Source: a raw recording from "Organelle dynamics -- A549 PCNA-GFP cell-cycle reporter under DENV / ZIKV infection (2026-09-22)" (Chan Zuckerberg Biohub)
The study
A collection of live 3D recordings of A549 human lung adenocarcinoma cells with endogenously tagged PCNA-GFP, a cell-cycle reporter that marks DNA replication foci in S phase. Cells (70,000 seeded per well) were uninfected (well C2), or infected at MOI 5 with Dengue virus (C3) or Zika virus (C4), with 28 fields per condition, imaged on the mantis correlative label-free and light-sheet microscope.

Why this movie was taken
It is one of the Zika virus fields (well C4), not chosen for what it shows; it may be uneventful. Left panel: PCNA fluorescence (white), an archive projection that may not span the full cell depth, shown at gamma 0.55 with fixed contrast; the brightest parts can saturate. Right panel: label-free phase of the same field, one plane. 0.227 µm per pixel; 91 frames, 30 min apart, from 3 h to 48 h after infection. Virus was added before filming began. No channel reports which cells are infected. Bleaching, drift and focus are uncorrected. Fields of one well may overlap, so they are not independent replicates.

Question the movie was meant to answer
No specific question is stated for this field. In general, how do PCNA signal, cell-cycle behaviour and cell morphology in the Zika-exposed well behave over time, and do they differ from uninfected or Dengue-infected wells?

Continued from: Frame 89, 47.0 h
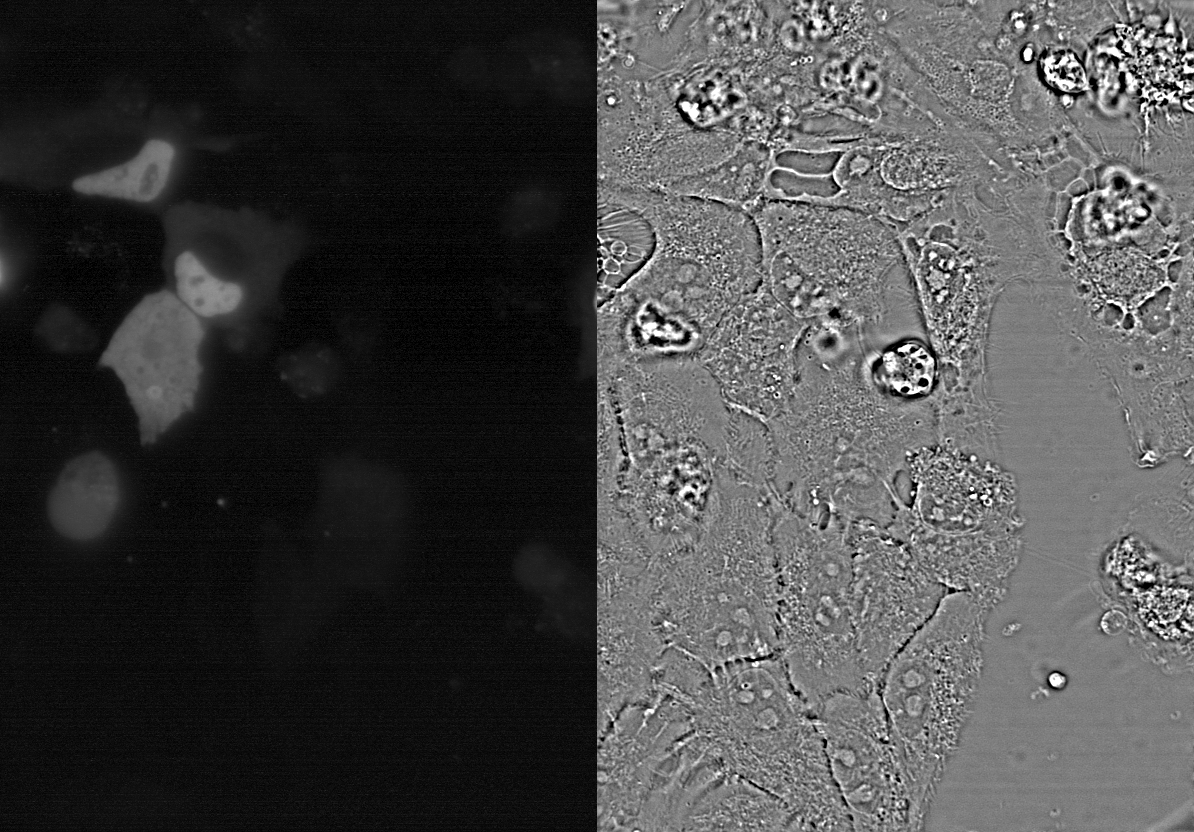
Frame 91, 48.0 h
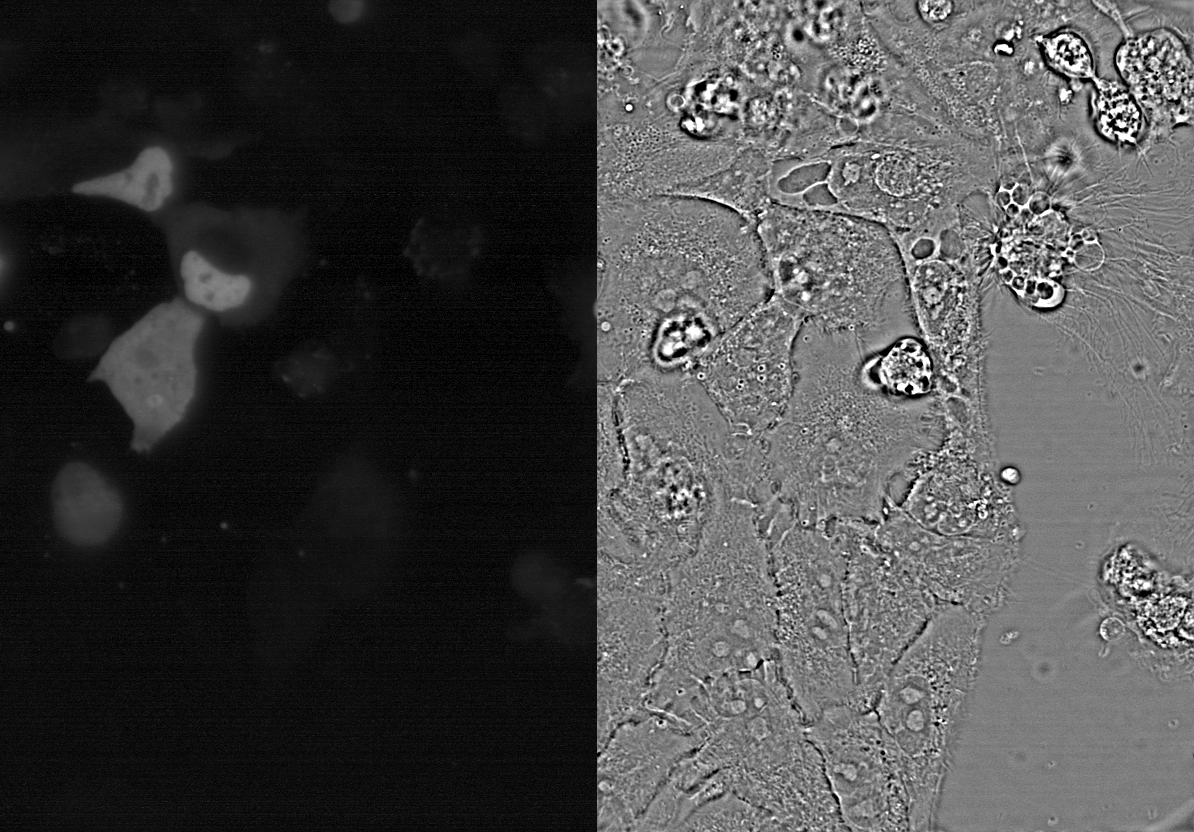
Another upper-island cell beside the gap probably begins to die. It is still broad at 47.5 h, with rounded vacuole-like spaces around its rim, but by 48.0 h has collapsed into a cluster of large blebs. Dense retraction fibres fan across the area it vacated, so its adhesions outlasted the contraction, which is probably actomyosin-driven. Faint fluorescent puncta now coincide with the cluster, probably through compaction. The speed fits apoptosis, but recovery cannot be excluded as filming ends here. Nearby, two refractile bodies joined by a narrow bridge emerge from a granular mass; they could be apoptotic fragments or late daughters.

The sister survives 16 h after separation with PCNA still almost uniform, and small excluded spots suggest vesicles. The older PCNA-positive nuclei still in view end without foci, and the swollen corpse still holds PCNA.

Overall, the few tagged cells moved from cycling to prolonged focus-free states, while untagged neighbours went on dividing, most recently at 45–46 h, as deaths accumulated. That mix is compatible with Zika acting unevenly from cell to cell, but this field alone cannot show it.

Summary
PCNA clamps polymerases to DNA, so replication foci mark S phase and diffuse nuclear PCNA marks G1 or G2. At mitosis the envelope opens and PCNA spreads through the cell. The few visibly tagged A549 cells cycled early. One divided at 4.0–4.5 h; its neighbour, replicating at 3.0 h, lost its foci by 11.0 h and divided at 12.0–12.5 h. Both daughter pairs rebuilt PCNA-rich nuclei within about 4.5 h. One older daughter replicated from about 18 h to 29.5–30 h and separated into daughters by 32.0 h. Its sister and the newer pair never showed foci while visible. The last daughters barely enriched nuclear PCNA; one collapsed at 38.5 h and became a swollen corpse, while the other survived to 48.0 h with nearly uniform PCNA. Untagged cells divided throughout, with condensed chromatin visible at 7.5, 10.0, 14.0–14.5, 18.0, 26.5, 32.0–33.5, 36.5 and 45.0 h. Probable apoptosis began at 23.5 h with an isolated cell, recurred from 28.5 h and continued to 48.0 h, leaving refractile bodies and stretched neighbours.

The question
This field partly answers how the Zika-exposed well behaves. Exposed cells can finish S phase and divide, and some still divide at 45–46 h, so there is no field-wide arrest. Alongside this, tagged nuclei become focus-free, one pair retains nuclear PCNA poorly, cytoplasm becomes vacuolated and death accumulates. Three uninfected fields grew denser with few collapsed cells and still had S-phase nuclei at 48.0 h; a second Zika field also filled with refractile corpses and showed few foci after about 28 h; the Dengue field already had several corpses at 23.0 h. Death at high dose fits earlier reports of A549 apoptosis by 48 h (discussed in PMC7349056). Long focus-free periods do not distinguish the wells: one uninfected nucleus was smooth whenever checked from 3.0 to 29.5 h, then replicated. These are a handful of fields, compared by eye and without an infection marker, so they suggest virus-associated death without proving it in any cell.

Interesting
1. The last daughters failed to re-concentrate PCNA, unlike the two earlier pairs. An uninfected pair was also slow, only modestly enriched at 8 h, but clearly nuclear by 12 h; the survivor here had not recovered by 16 h. A leaky envelope, weak import or faulty mitosis could explain this. I am confident of the failure, but not of its cause. Follow an NLS reporter, lamin and DNA, then stain for viral antigen.

2. Division and death ran side by side: cells completed mitosis at 33–34 h, 36.5–37 h and 45–46 h close to fresh corpses. Unequal infection, or interferon-protected bystanders, could explain it; in other work RIG-I signalling protects A549 cells from Zika-induced apoptosis (PMC7349056). The coexistence is clear, its cause uncertain. Combine a Zika reporter with PCNA and a caspase sensor, and ask whether dividing cells are uninfected.

3. One nucleus, oval until about 31 h, became indented around a PCNA-poor cytoplasmic zone by 33–35 h and stayed so to 48.0 h, and the last daughters' nuclei bent around similar zones. Zika replication vesicles cluster beside the nucleus in A549 cells (PMC13288479), but a Golgi–centrosome region is possible and an uninfected field also held a deeply lobed nucleus. I am confident of the shape and have low confidence in a viral cause. Stain for dsRNA, Zika NS proteins, ER, Golgi and centrosomes, and compare indentation frequency across all three wells.

